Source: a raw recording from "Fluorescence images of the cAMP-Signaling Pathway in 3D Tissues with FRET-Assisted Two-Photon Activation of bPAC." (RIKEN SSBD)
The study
The authors fuse the light-activated adenylyl cyclase bPAC to mTFP1, a two-photon antenna that passes energy to bPAC by FRET (2pabPAC), so that cAMP production can be aimed at chosen cells. PKA activity is read with the FRET sensor Booster-PKA in MDCK cysts and mouse liver.

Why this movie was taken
It is one of several liver recordings with 2pabPAC; others carry the Y72L mutant as a control. It shows mouse liver hepatocytes (in vivo, inferred; male per file name). Left: sensor brightness (grey). Right: smoothed acceptor/donor ratio over the baseline median, shaded by brightness, from blue (0.85) through cyan, green and yellow to red (1.45 or more); higher means more PKA activity. Two-photon imaging at 1040 nm, mean of 5 central planes 2 µm apart, 0.530 µm/pixel. Three runs of 5 frames, every 30 s, separated by single black frames: baseline 0-121 s; after local two-photon stimulation 212-332 s; after whole-field one-photon light (mercury lamp, inferred) 384-505 s. Light is inferred to fall in the pauses; exact times, doses and targets are unknown. There is no motion or bleaching correction.

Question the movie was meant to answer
Does PKA activity change after local two-photon stimulation or whole-field light, and if so, where in the field?

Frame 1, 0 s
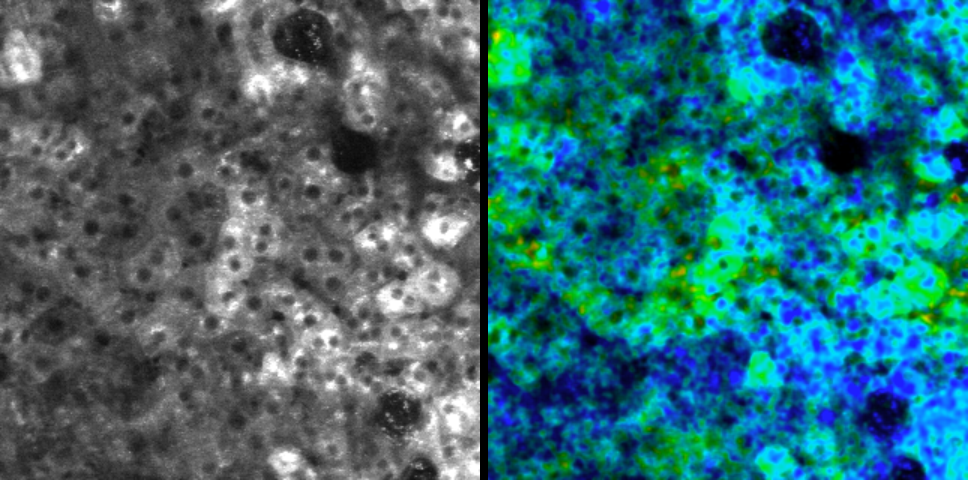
These are hepatocytes in a living mouse liver, packed into plates, their cytoplasm filled with Booster-PKA around dark, round nuclei that exclude most of the sensor; several cells show two nuclei, as is common in hepatocytes. Sensor brightness differs greatly between neighbours, so expression is mosaic, and 2pabPAC dose probably varies too. The nearly sensor-free round profiles are about 25-30 µm across, the size of a hepatocyte, and most hold bright granules, so they are probably non-expressing or damaged cells; the smooth one without obvious granules could be a vessel lumen.

Normally glucagon or adrenaline acts through Gs-coupled receptors to activate adenylyl cyclase. The resulting cAMP releases PKA's catalytic subunits, which drive glycogen breakdown and glucose output, while phosphodiesterases and phosphatases end the signal. In other work, hepatocyte gap junctions pass small messengers, so cAMP might spread between neighbours. 2pabPAC bypasses the receptors: mTFP1 absorbs two-photon light and hands the energy to bPAC, which makes cAMP directly. The experiment asks whether PKA then rises only in targeted cells, and whether whole-field light recruits the rest.

Before stimulation, PKA activity looks low: most cells sit toward the bottom of the ratio scale. Some bright cells read moderately higher than their neighbours, which may be real differences in tone or uneven sensor signal. The few small, high-ratio specks lie mainly in dim areas and are more likely noise or autofluorescence than active cells.

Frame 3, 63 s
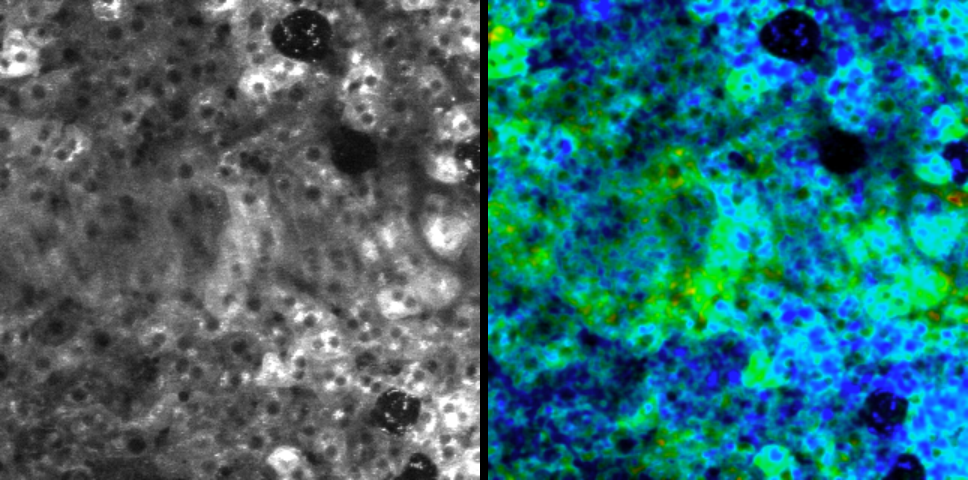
PKA activity in the hepatocytes holds at its resting level: no cell or patch rises steadily over the first minute. The differences between cells persist, with the central strip of bright cells and the patch near the right edge still reading moderately higher than their neighbours. That stability points to a lasting difference in tone, expression or optical bias, not a spontaneous cAMP pulse. It also means that the 1040 nm imaging light is not visibly driving PKA upward scan by scan. It does not exclude constant bPAC activity in the dark, which would already be part of the resting level; in cultured neurons, bPAC raised the resting Booster-PKA ratio without light (PMC8522238).

Nuclei across the middle of the field lose their sharp outlines at 63 s, probably because breathing or pulse moved the liver during the scan; the cells there have not changed.

At least four of the sensor-poor round profiles keep bright granules in the same places over these scans. Flowing blood would carry them away, which supports fixed, non-expressing cells rather than open vessels.

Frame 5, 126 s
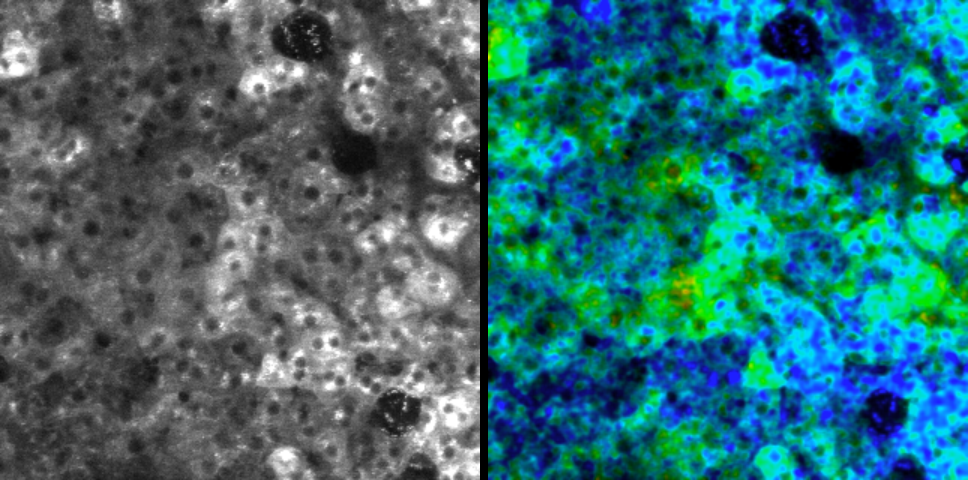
The hepatocytes finish the baseline run with PKA activity still at rest. No cell or connected group shows a sustained rise, and the brighter central strip and right-hand patch keep their moderately higher ratios. Steady cAMP production balanced by phosphodiesterases, and PKA balanced by phosphatases, would give this plateau, although a steady ratio cannot show how fast that turnover runs.

The nuclei across the middle are sharp again, single and paired, in the same cell layer. That supports the earlier reading of tissue movement rather than a change in the cells.

A small high-ratio spot beside the lower central strip recurs in about the same place but shifts and changes shape between scans, so random noise alone does not explain it. A lasting local difference blurred by motion is more likely than a growing PKA response. A response to light should therefore exceed this flicker, persist over several scans and follow cell or tissue boundaries.

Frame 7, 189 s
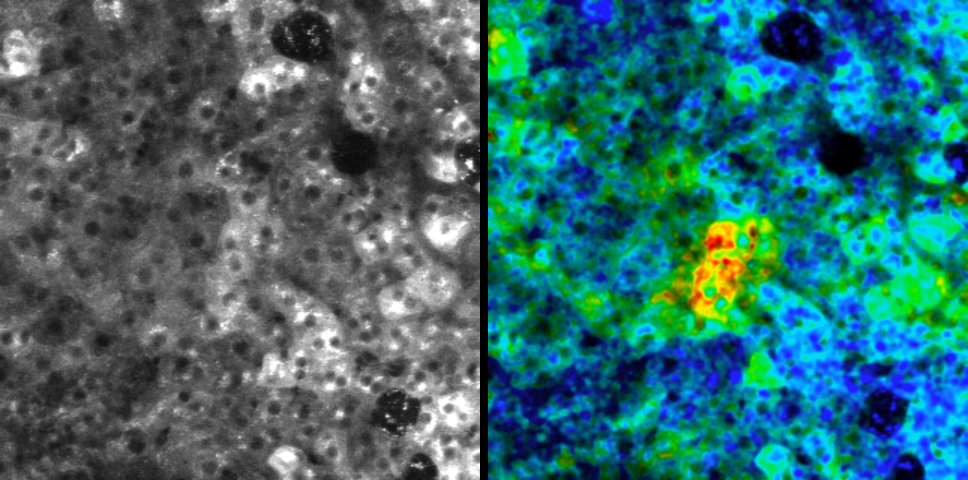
A connected group of hepatocytes in the central strip, roughly 50 µm across, has switched PKA on. Its mean ratio climbs from about 1.05 to 1.26, with patches of cytoplasm near the top of the scale, in the first scan after local stimulation (about 212 s on the recording schedule). Probably two-photon light drove their 2pabPAC to make cAMP, which freed PKA's catalytic subunits to phosphorylate the sensor. The rise falls within the imaging gap, so its speed is unknown.

Sensor brightness and cell shape in the group barely change, which argues against gross bleaching or injury. In two Y72L recordings of the dataset, where the mTFP1 antenna is inferred to be disabled, local light gave no rise in one and a weak rise, under half as large, in the other. Most of the response therefore probably needs the antenna. Y72L leaves bPAC in place, so proving that cAMP is the messenger would need a cyclase-dead bPAC or a sensor that PKA cannot phosphorylate.

The response has a fairly sharp edge: the strip's upper end and the bright cells below stay at baseline, and the right-hand patch rises only about 0.03. Dim cells touching the group rise by about 0.05, which could reflect stray light, blurring or cAMP passing through gap junctions. The spot beside the lower strip was already raised, so it is not clear evidence of spread.

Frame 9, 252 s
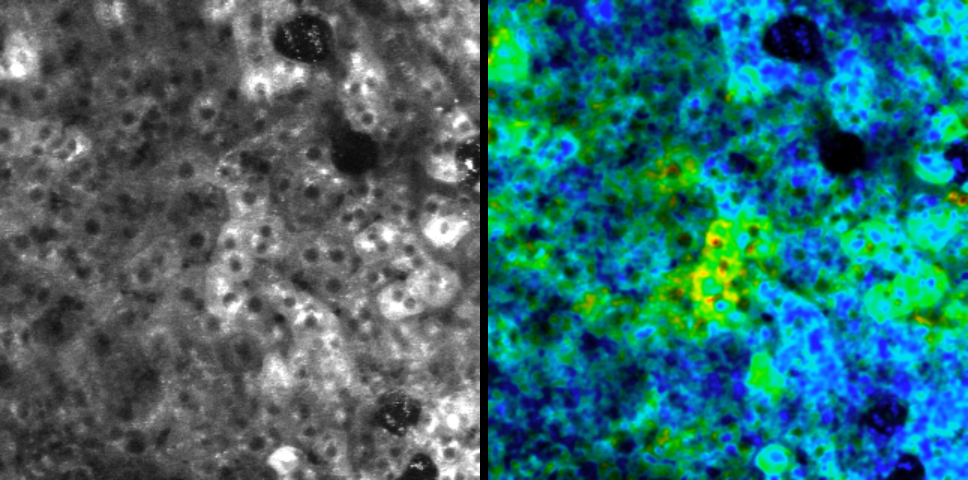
The stimulated hepatocytes are already switching PKA off. The group's ratio falls in both successive scans, losing about half its rise in a minute, but is still above its own baseline. Because the second post-stimulus scan is already lower, PKA probably peaked near or before the first, though a brief peak between the two scans would be missed. In cultured neurons, bPAC-driven cAMP signals halved within about 10 s of their peak after a brief flash, whereas PKA read with Booster-PKA took about 10 min to return with a related cyclase (PMC8522238). Here too, phosphodiesterases may clear cAMP early, PKA subunits reassociate, and phosphatases strip the sensor more slowly; the decay itself cannot show which step is slowest.

The same cells remain recognisable and their brightness holds, so tissue movement or sensor loss is an unlikely cause. The fall also suggests that 1040 nm imaging does not drive bPAC enough to sustain the response.

As the group fades, its neighbours do not switch on in turn, and the adjoining bright cells stay low. Any cAMP passing through gap junctions is therefore probably degraded or diluted below what activates PKA detectably. The scattered raised spots in dim tissue remain within flicker.

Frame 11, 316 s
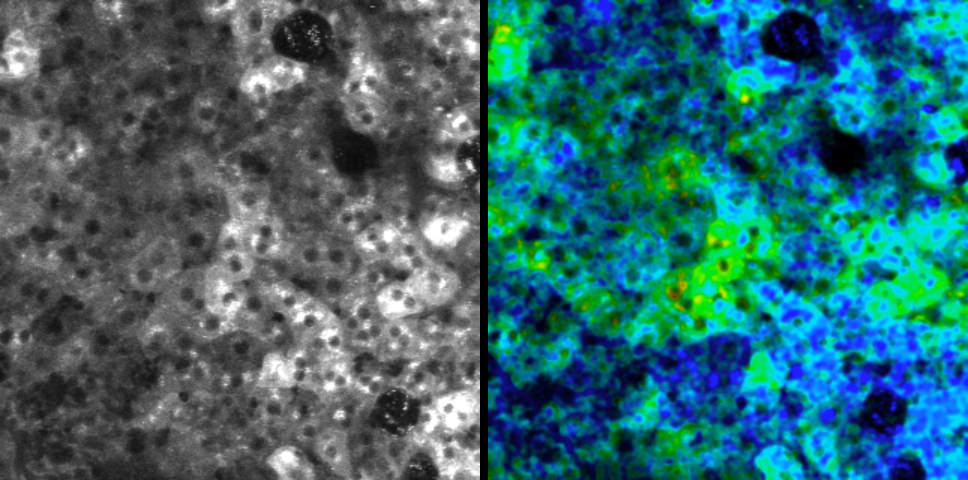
The stimulated hepatocytes keep switching PKA off but have not finished. By the last scan of the run (about 332 s on the schedule), two minutes after the first post-stimulus scan, the group keeps only about a quarter of its rise. Its mean has fallen from 1.26 to 1.11, against about 1.05 at rest, which corresponds to a half-time of roughly a minute. The cells lower in the group are almost back to rest, while those higher up keep about a third of their rise. Probably bPAC is already dark and the tail reflects residual cAMP, or phosphatases still working through the phosphorylated sensor; the ratio cannot separate these. Whole-field light will therefore act on cells that start from a slightly unequal baseline.

Dimmer hepatocytes beside the group read moderately high, but no higher than before stimulation, so the band they form, with its sharp lower border, is a resting difference and not a lingering response. The weak rise that flanking cells showed at first is gone, and no band advances outward. That is evidence against a spreading cAMP wave. The small high-ratio spot at the group's edge is likewise at its resting value.

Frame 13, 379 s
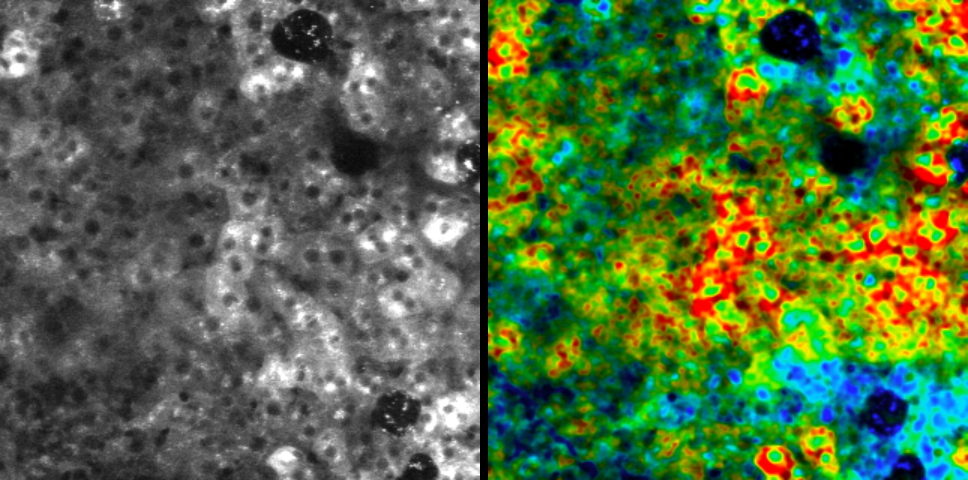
Hepatocytes across most of the field have now switched PKA on, in the first scan after the pause that probably held the whole-field light (about 384 s on the schedule). The stimulated group climbs again from about a quarter of its first rise to a mean near 1.36, higher than after local light. The strip's upper end, the right-hand patch and isolated bright cells near the sensor-free round profiles jump to 1.3-1.35, with patches at the top of the scale. Because the upper strip and right-hand patch barely answered before, they were competent but apparently untargeted, so local light, not a lack of 2pabPAC, set the first response's borders.

Recruitment is patchy: bright cells around the granule-filled profile low in the field rise by only about 0.05, and some beside the upper granule-filled profile respond weakly, while single cells low in the field respond strongly. Mosaic 2pabPAC expression probably explains this. The low band has a nearly straight upper edge and runs almost across the field, so uneven light or motion during scanning may contribute.

Near-simultaneous activation of separated cells favours direct light over gap-junction relay. Only a few per cent of the field saturates, so the broad pattern is reliable, though peaks inside the central group are clipped. Y72L cells in the same dataset also respond strongly to whole-field light, as expected if one-photon light drives bPAC without the antenna; they therefore cannot exclude a direct light effect on the sensor.

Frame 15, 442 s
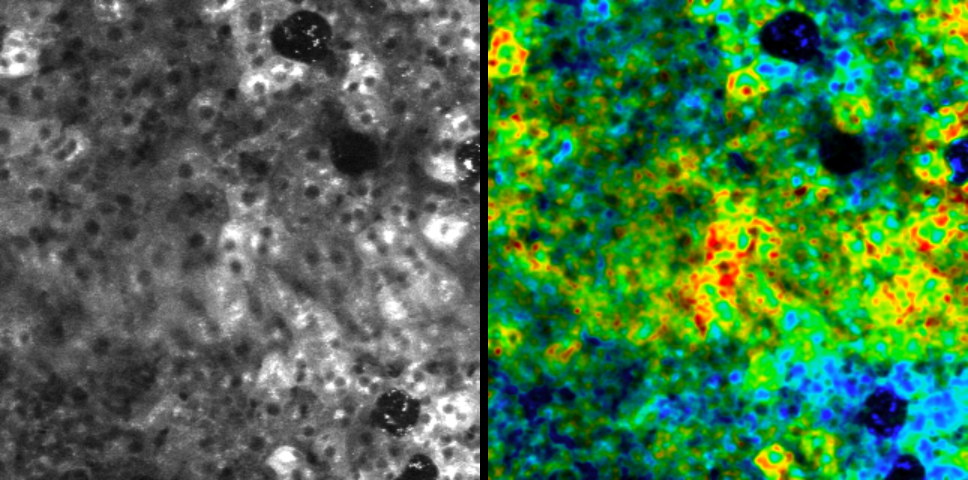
Hepatocytes across the field are now switching PKA off together, as they would if the light pulse had ended and bPAC had gone dark. The right-hand patch and the isolated cells near the sensor-free round profiles fall from near the top of the scale to upper-intermediate in two successive scans. The twice-stimulated central group stays near the ceiling for one scan, then drops, keeping a few of the highest areas. The strip's upper end, which local light had not activated, does the same, so the delay is not a trace of the first stimulation. It may reflect more 2pabPAC or a longer cAMP signal in the bright strip, and clipping in the brightest patches could hide an earlier decline.

The bright cells around the low granule-filled profile still barely respond, even as the active single cells beside them fade. A delayed response or relay of cAMP through gap junctions is therefore less likely, though the frames cannot tell whether these cells lack 2pabPAC or got too little light. The edge of this silent area holds its place from scan to scan, which argues against motion during one scan as its cause.

Low-ratio nuclei inside active cells say little about nuclear PKA, because they hold little sensor. Central nuclei smear at 442 s, probably from tissue motion, but the decline extends well beyond them.

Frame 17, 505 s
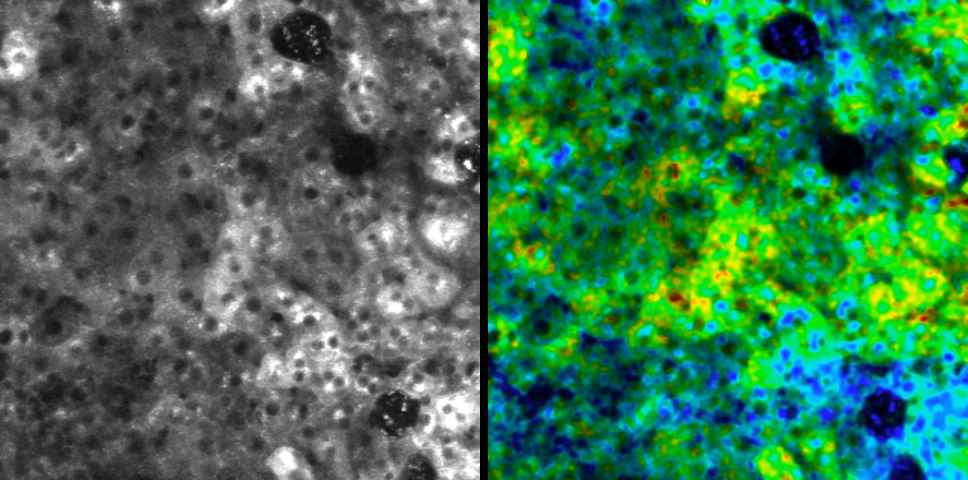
The hepatocytes are still switching PKA off together and have not finished when the recording ends, about two minutes after the first scan following whole-field light. The twice-stimulated central group falls by similar steps in the last two scans, from a mean of about 1.30 to 1.20, ending level with the right-hand patch. The isolated cells near the sensor-free round profiles and the single cells low in the field fade too, probably as phosphodiesterases and phosphatases outlast bPAC's activity.

Recovery is slower than after local light. About half the rise remains two minutes after the first scan, in the central group and in cells activated only once, whereas the group kept about a quarter after local stimulation; the half-times are roughly two minutes and one minute. A stronger dose could load the cells with more cAMP and phosphorylated sensor. A small stimulated group may also lose cAMP to resting neighbours through gap junctions, an outlet that closes when most cells are active; this is a guess.

The bright cells around the low granule-filled profile stay within about 0.05 of baseline throughout, so the responding cells' cAMP does not detectably recruit them. A drift of about half a micrometre and small focus changes are too slight to explain the shared decline.

PKA thus rose locally after two-photon light and widely but unevenly after whole-field light, both reversibly; attributing this to cAMP still needs a cyclase-dead bPAC or a sensor that PKA cannot phosphorylate.

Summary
Hepatocytes normally raise cAMP through hormone receptors. Here 2pabPAC makes it directly, cAMP frees PKA's catalytic subunits, and Booster-PKA reports their activity. PKA held a steady, slightly uneven resting level through baseline (0-126 s). After local two-photon stimulation, one connected group of central hepatocytes, roughly 50 µm across, switched PKA on by the 189 s frame (about 212 s on the schedule), its mean ratio rising from about 1.05 to 1.26. The group lost half of that rise within about a minute and kept about a quarter when that run ended, while most neighbours stayed at baseline. In the first scan after the presumed whole-field light (379 s), hepatocytes across most of the field switched PKA on, including the right-hand patch and isolated cells. The central group rose again, to about 1.36, but the bright cells around the low granule-filled profile stayed near baseline. All responders then declined together, more slowly than after local light, and still held about half their rise at 505 s. Probably bPAC went dark, phosphodiesterases cleared cAMP and phosphatases reset the sensor; the ratio cannot separate these steps.

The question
Yes, PKA activity rises after both stimuli. After local stimulation the rise is confined mainly to the central group, with a weak increase in the cells touching it (189 s) that is gone by 252 s. After whole-field light it spreads to the centre, right-hand patch and scattered cells, but not to the low bright cells (379 s), and has about half reversed by 505 s. The movie answers when and where clearly at tissue scale. It answers why only partly: targets, doses and light times are unknown, and the rise falls in unrecorded gaps. In two Y72L recordings of the dataset, local light gave little or no rise while whole-field light still raised the ratio, so the local response probably needs the mTFP1 antenna. Y72L does not test cAMP dependence; a cyclase-dead bPAC or a sensor that PKA cannot phosphorylate would.

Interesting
1. The low bright hepatocytes stay nearly unresponsive while single cells beside them activate (379 s). They may lack 2pabPAC, receive too little light or degrade cAMP faster. The difference is clear, its cause uncertain. Imaging mTFP1 separately, then giving forskolin or glucagon, would test whether their PKA and sensor can respond.

2. The locally activated group does not visibly recruit its neighbours (252 s), although hepatocytes are known to be coupled by gap junctions. It also recovers about twice as fast (half-time about one minute) as cells do after whole-field light (about two minutes). Phosphodiesterases may keep cAMP below PKA's threshold in the next cell, and leakage into resting neighbours might speed the local recovery, but a weaker light dose could too. I am moderately sure there is no strong relay; weak spread is possible. Stimulating one cell with and without phosphodiesterase or gap-junction inhibitors, at matched dose and with a cAMP sensor, would test this.

3. At least four sensor-poor round profiles, about the size of a hepatocyte, keep bright granules from 0 to 505 s. They are probably cells rather than flowing blood, perhaps non-expressing or damaged hepatocytes with lipofuscin; their identity is a guess. A vascular dye, a viability dye and emission spectra would distinguish these.

